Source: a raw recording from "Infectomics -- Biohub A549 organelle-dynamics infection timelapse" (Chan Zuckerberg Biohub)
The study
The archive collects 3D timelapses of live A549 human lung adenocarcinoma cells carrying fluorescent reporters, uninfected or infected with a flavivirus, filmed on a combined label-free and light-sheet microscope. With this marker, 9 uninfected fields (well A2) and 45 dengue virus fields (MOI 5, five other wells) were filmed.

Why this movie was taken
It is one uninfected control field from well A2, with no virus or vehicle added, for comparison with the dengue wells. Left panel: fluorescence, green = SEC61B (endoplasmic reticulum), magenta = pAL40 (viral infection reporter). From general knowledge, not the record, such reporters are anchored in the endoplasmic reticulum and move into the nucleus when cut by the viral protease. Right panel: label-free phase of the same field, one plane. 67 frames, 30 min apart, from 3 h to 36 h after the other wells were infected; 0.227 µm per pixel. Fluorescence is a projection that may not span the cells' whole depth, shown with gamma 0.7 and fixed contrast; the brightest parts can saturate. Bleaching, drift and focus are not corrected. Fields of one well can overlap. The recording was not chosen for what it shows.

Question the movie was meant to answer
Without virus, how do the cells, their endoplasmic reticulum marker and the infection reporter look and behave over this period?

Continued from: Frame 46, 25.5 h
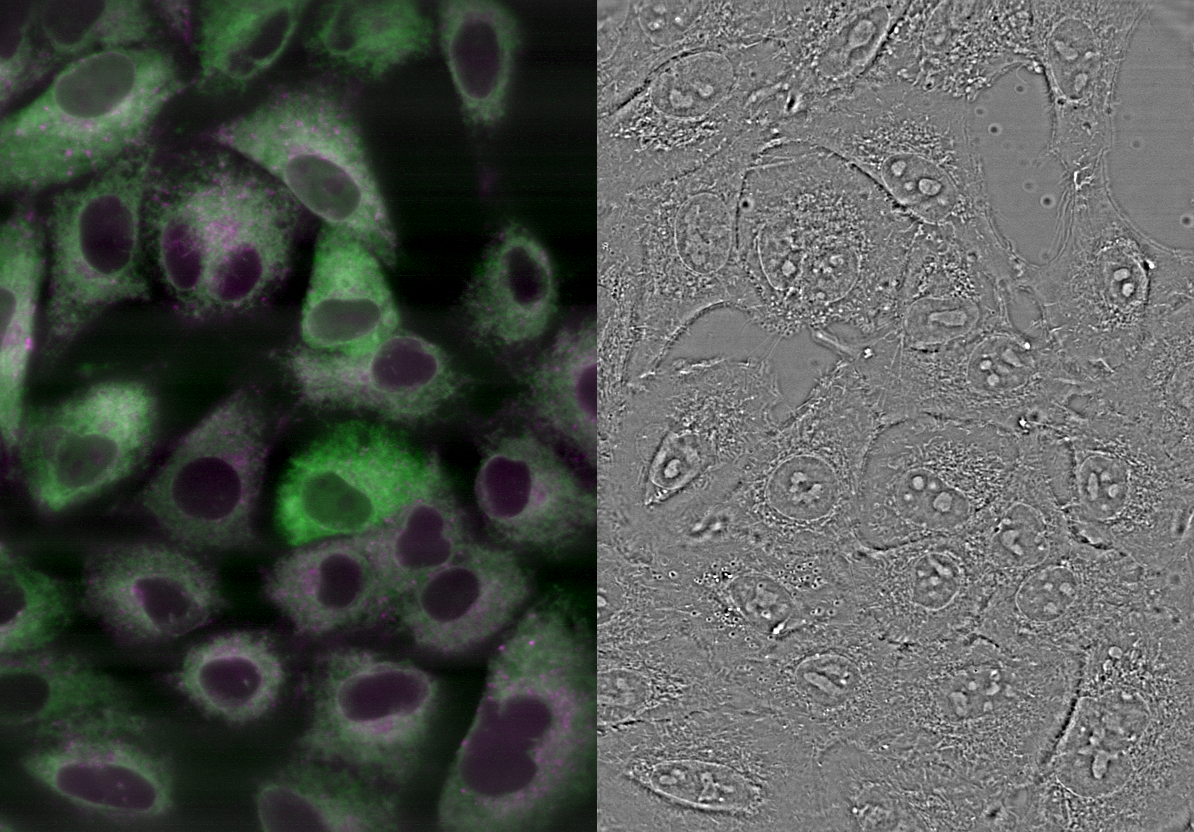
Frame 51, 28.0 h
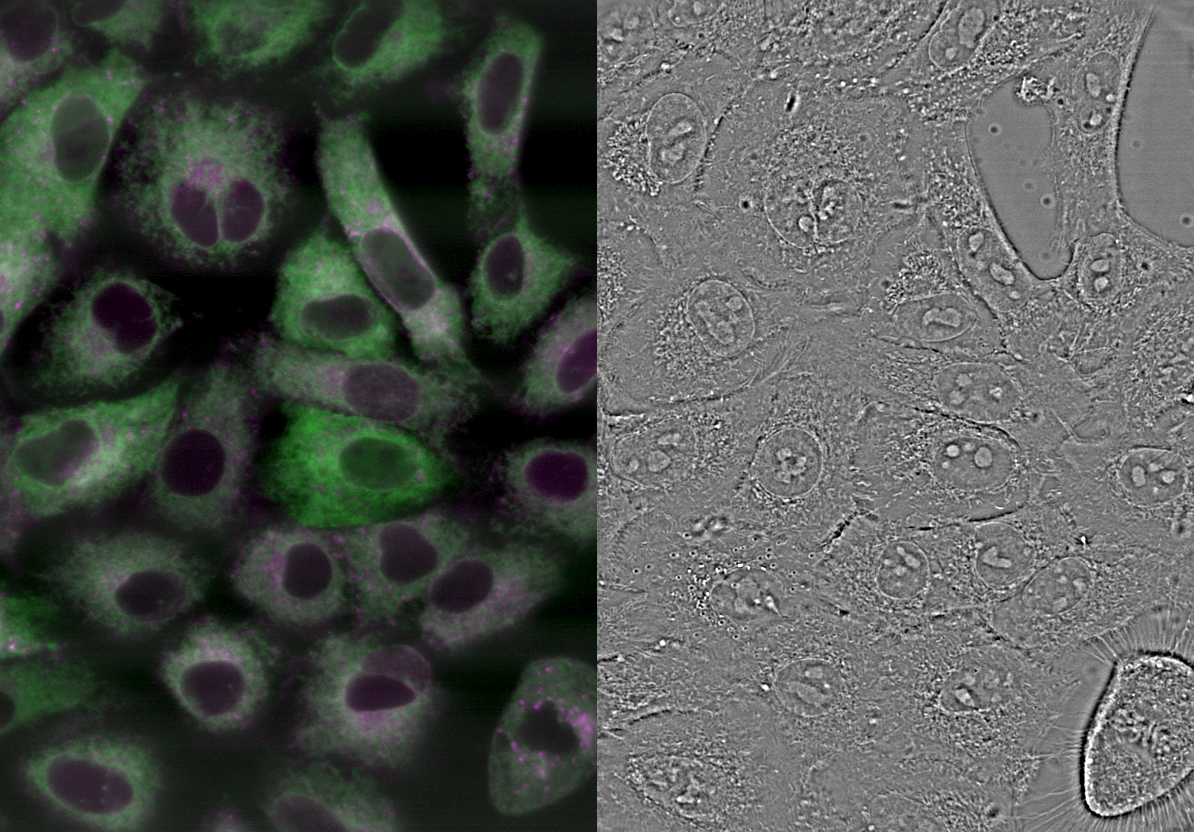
The large bilobed cell rounds up and probably enters mitosis. Its nucleus is still enclosed at 27.5 h, but by 28 h the cell has contracted onto many retraction fibres, and SEC61B surrounds an irregular ER-poor centre without a smooth rim. A bilobed or polyploid nucleus evidently does not prevent rounding, though division is not yet visible. Its bright pAL40 puncta reappear near the margin, supporting earlier dispersal or movement out of depth over loss.

Farther along the same edge of the field, another cell contracts onto retraction fibres at 27.5 h. Its angular ER-poor centre lacks both a smooth SEC61B rim and the usual weak nuclear pAL40, so this is probably mitosis. By 28 h a spread cell with a rimmed nucleus lies there, and any sister is out of view.

The gap beside the presumed binucleate cell closes by 26.5 h as its neighbour moves in. The binucleate cell's nuclei draw together along a SEC61B-lined seam, and its pAL40 cluster tightens again in their notch, so the loosening at 25.5 h was temporary. Another neighbour elongates along the remaining gap. Nuclear pAL40 stays weak.

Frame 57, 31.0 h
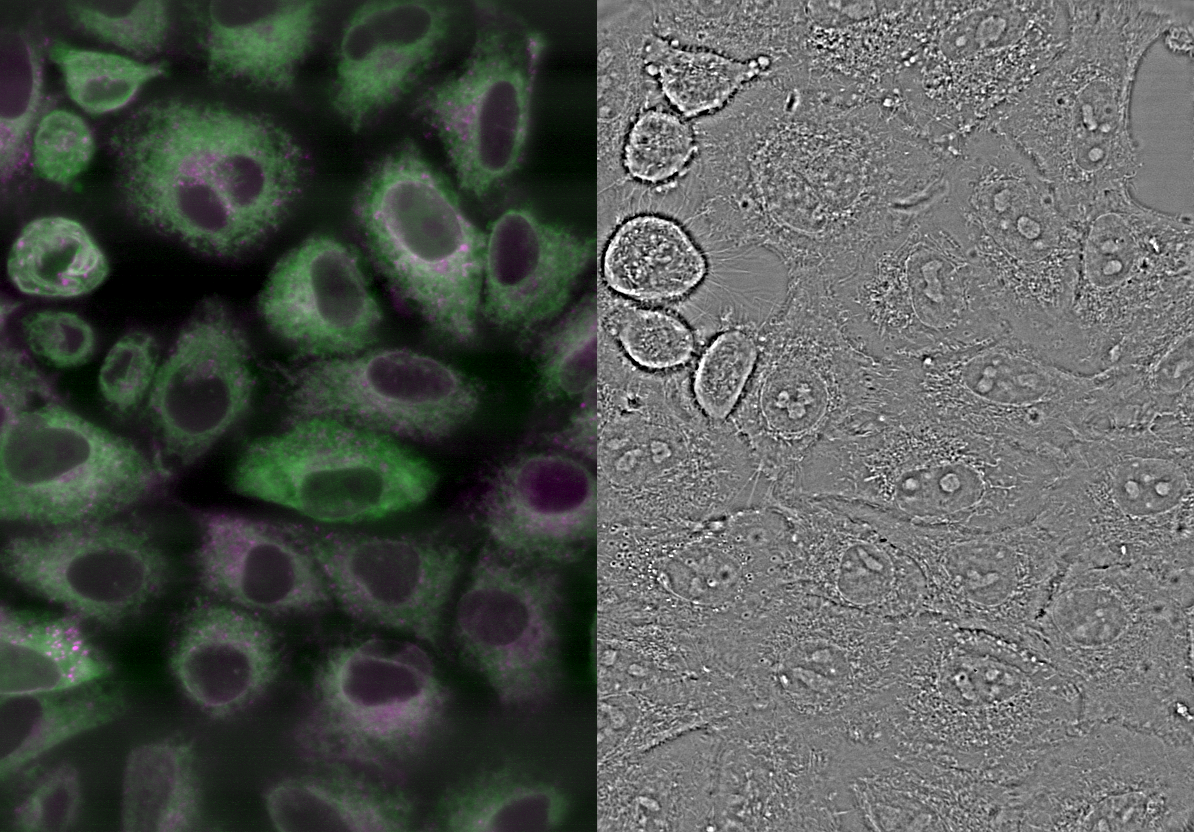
Mitosis returns in a burst, with three neighbours at the field edge dividing or rounding within an hour. One cell has a smooth oval nucleus at 30 h, a jagged ER-free bar inside a sphere at 30.5 h, probably a metaphase plate seen edge-on, and two daughters at 31 h. The brighter cell above contracts around an ER-poor centre and splits on the same schedule. Between them, a bilobed cell is now a sphere on retraction fibres, with SEC61B sheets around an ER-poor centre. The first cell's nuclear fold at 28.5–29 h smoothed out before mitosis, so the branching I called prophase folding at 21 h is not specific by itself.

The large cell becomes two blebbing bodies by 28.5 h, and by 29 h each is flat with a rebuilt SEC61B rim, one with a pAL40 cluster beside its nucleus. Its bilobed nucleus therefore did not prevent cytokinesis. A lower-edge cell divides by 29.5 h. The presumed binucleate cell stays spread, its nuclei shifting around the pAL40 cluster; tetraploid arrest is possible but unproven. A tapered neighbour retracts its tail and broadens as the adjoining gap closes. Nuclear pAL40 stays weak.

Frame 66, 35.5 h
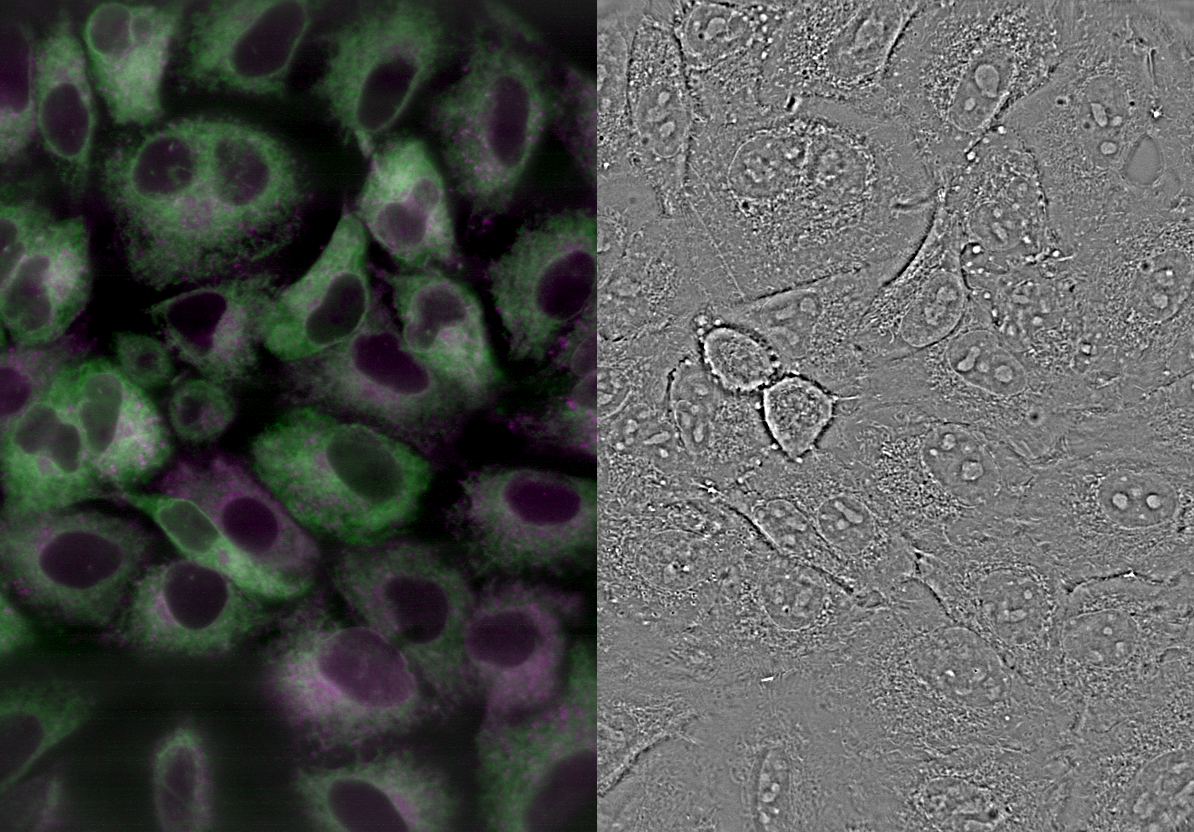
Division continues to fill the field. By 31.5 h the bilobed sphere has become two bright daughters with blebbing margins, so a lobed nucleus did not block division here either; crowding then makes the sisters hard to tell apart. Two more cells go from flat at 33 h to compact, separated daughters by 34 h. The dim cell in the cluster is flat at 34 h, a sphere around an ER-poor centre at 35 h, and two bodies at 35.5 h. Several recent daughters acquire lobed or heart-shaped nuclei with dense ER and pAL40 puncta in the hollow, so lobing alone is weak evidence for the polyploidy I suggested at 23.5 h.

The presumed binucleate cell's nuclei become obscured by ER at 32–33 h, then reappear side by side with small SEC61B infoldings and the pAL40 cluster in their notch. It has not divided since about 5 h, which fits arrest or a lengthened cycle.

Spreading neighbours nearly close the last large gap. One nucleus in the lower cluster roughly doubles its pAL40 signal between 31 and 35 h. SEC61B signal over it rises too, and the pAL40 stays below half of the bright perinuclear level, so overlying ER, a change in nuclear height or leakage is likelier than cleavage. Elsewhere nuclear pAL40 remains weak through repeated divisions, leaving a stable uninfected baseline.

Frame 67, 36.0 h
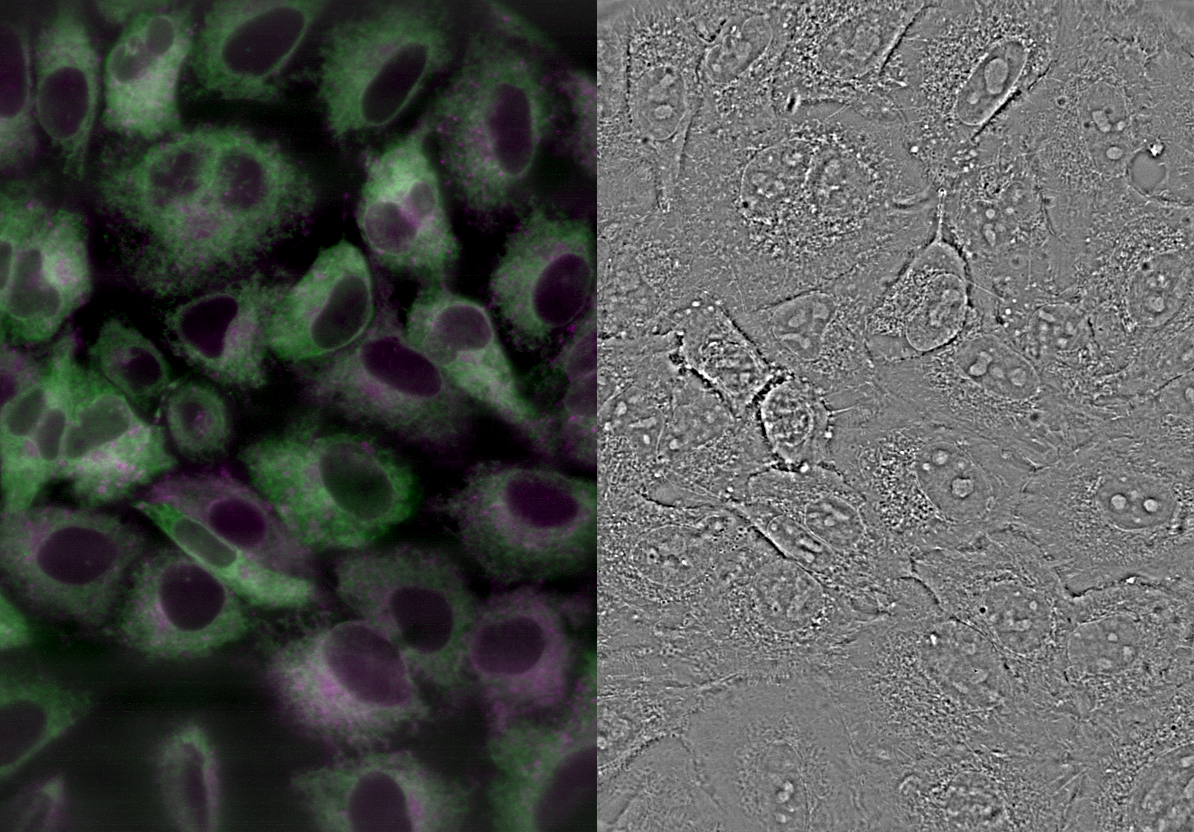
The newest daughters leave mitosis at different rates. The upper one elongates along its neighbour, and its nucleus enlarges behind a clearer SEC61B rim, while its sister stays compact on retraction fibres, with pAL40 puncta over its centre. Local adhesion and available space probably set how fast each respreads.

Nearby, the tapered bright cell pulls in its pointed end, leaving a thin strand to the cell above, as expected if actomyosin contraction outpaces release of an adhesion. The neighbour with the lobed nucleus extends an ER-filled tail, and its nucleus now looks rounder, although overlying ER may hide part of the lobe.

The presumed binucleate cell remains undivided. ER again blurs its nuclear outlines, probably through a small shift in nuclear height or focus, while the pAL40 cluster holds its place below the notch.

No nucleus gains conspicuous pAL40 signal. At the end of recording, the uninfected culture is crowded, motile and still proliferating, so division, nuclear deformation and juxtanuclear puncta are all normal background for the dengue wells.

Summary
A549 cells keep one continuous ER, marked by SEC61B as nuclear envelope, dense perinuclear ER and peripheral net, and remodel it as they crawl and divide. At 3 h the culture is sparse. More than twenty divisions follow between about 5 and 35.5 h. In most, a flat cell retracts, its smooth SEC61B rim disappears, ER surrounds an ER-poor centre, and two daughters appear within about an hour. Rims are usually rebuilt within another 30–60 min. Some cells divide without a full sphere in the sampled frames (13, 15.5 h), and cells with lobed nuclei divide too (28.5, 31.5 h). Bright daughters (10–11 h) inherit their mother's high SEC61B level, and pAL40 puncta are shared out, sometimes unequally (13.5 h).

Between divisions, cells ruffle, retract tails and deform their nuclei reversibly. Post-mitotic blebbing resolves by 14.5 h, and no death is identified. One pair of sisters draws back together from 7 h, loses its visible border by about 11 h, and persists as a presumed binucleate cell. By 36 h the field is crowded and still proliferating.

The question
The movie answers this clearly for visible behaviour and for the reporter's location. Without virus, cells spread, migrate and divide (3, 15.5, 31, 36 h). Their ER remains a net around a smooth rim, except during mitosis, with no lasting collapse or large ER aggregates. pAL40 stays mainly cytoplasmic: punctate early, more diffuse later. The typical nucleus carries about half the pAL40 signal of the cytoplasm around it throughout, even after divisions. One nucleus roughly doubles its weak signal (31–35 h) but stays dimmer than the reporter around it. In two dengue fields of the same experiment, the typical nucleus becomes more than three times brighter than its cytoplasm by 15 h, as expected of an ER-anchored reporter released by viral protease [PMC9640912]. Weak nuclear signal and juxtanuclear puncta are therefore background. Slow intensity trends remain uncertain because bleaching and focus are uncorrected, and one field cannot establish the range across the well.

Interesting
1. *Failed abscission.* Sisters born at about 5 h come to share one ER net, with a pAL40 cluster usually beside or between both nuclei and no division by 36 h. In other work, most cultured tetraploid cells arrest through p53 [PMC4505553], so this could be tetraploid arrest around a shared organizing centre. Binucleation is likely; arrest is uncertain. Membrane, centrosome and DNA labels, p53/p21 staining and longer filming would test it.

2. *Reversible nuclear bending.* Indented nuclei often hold dense ER and puncta in the hollow, and the bright cell's C-shape opens repeatedly (19, 23.5 h). Centrosomal or cytoskeletal load could cause this. The association is well supported; the cause is a guess. Tubulin, centrosome and lamin markers with nocodazole or blebbistatin would separate the possibilities.

3. *Fading pAL40 puncta.* Bright puncta are common at 3–11 h and sparse by 36 h. Both markers lose nearly half their typical brightness over the same period, so bleaching, dilution or altered depth explains part of this. Scaled to that dimming, the density of puncta still falls, but only by about 40%. Turnover may account for the rest. LysoTracker colocalization, lysosomal inhibition and fields imaged only at the end would help.

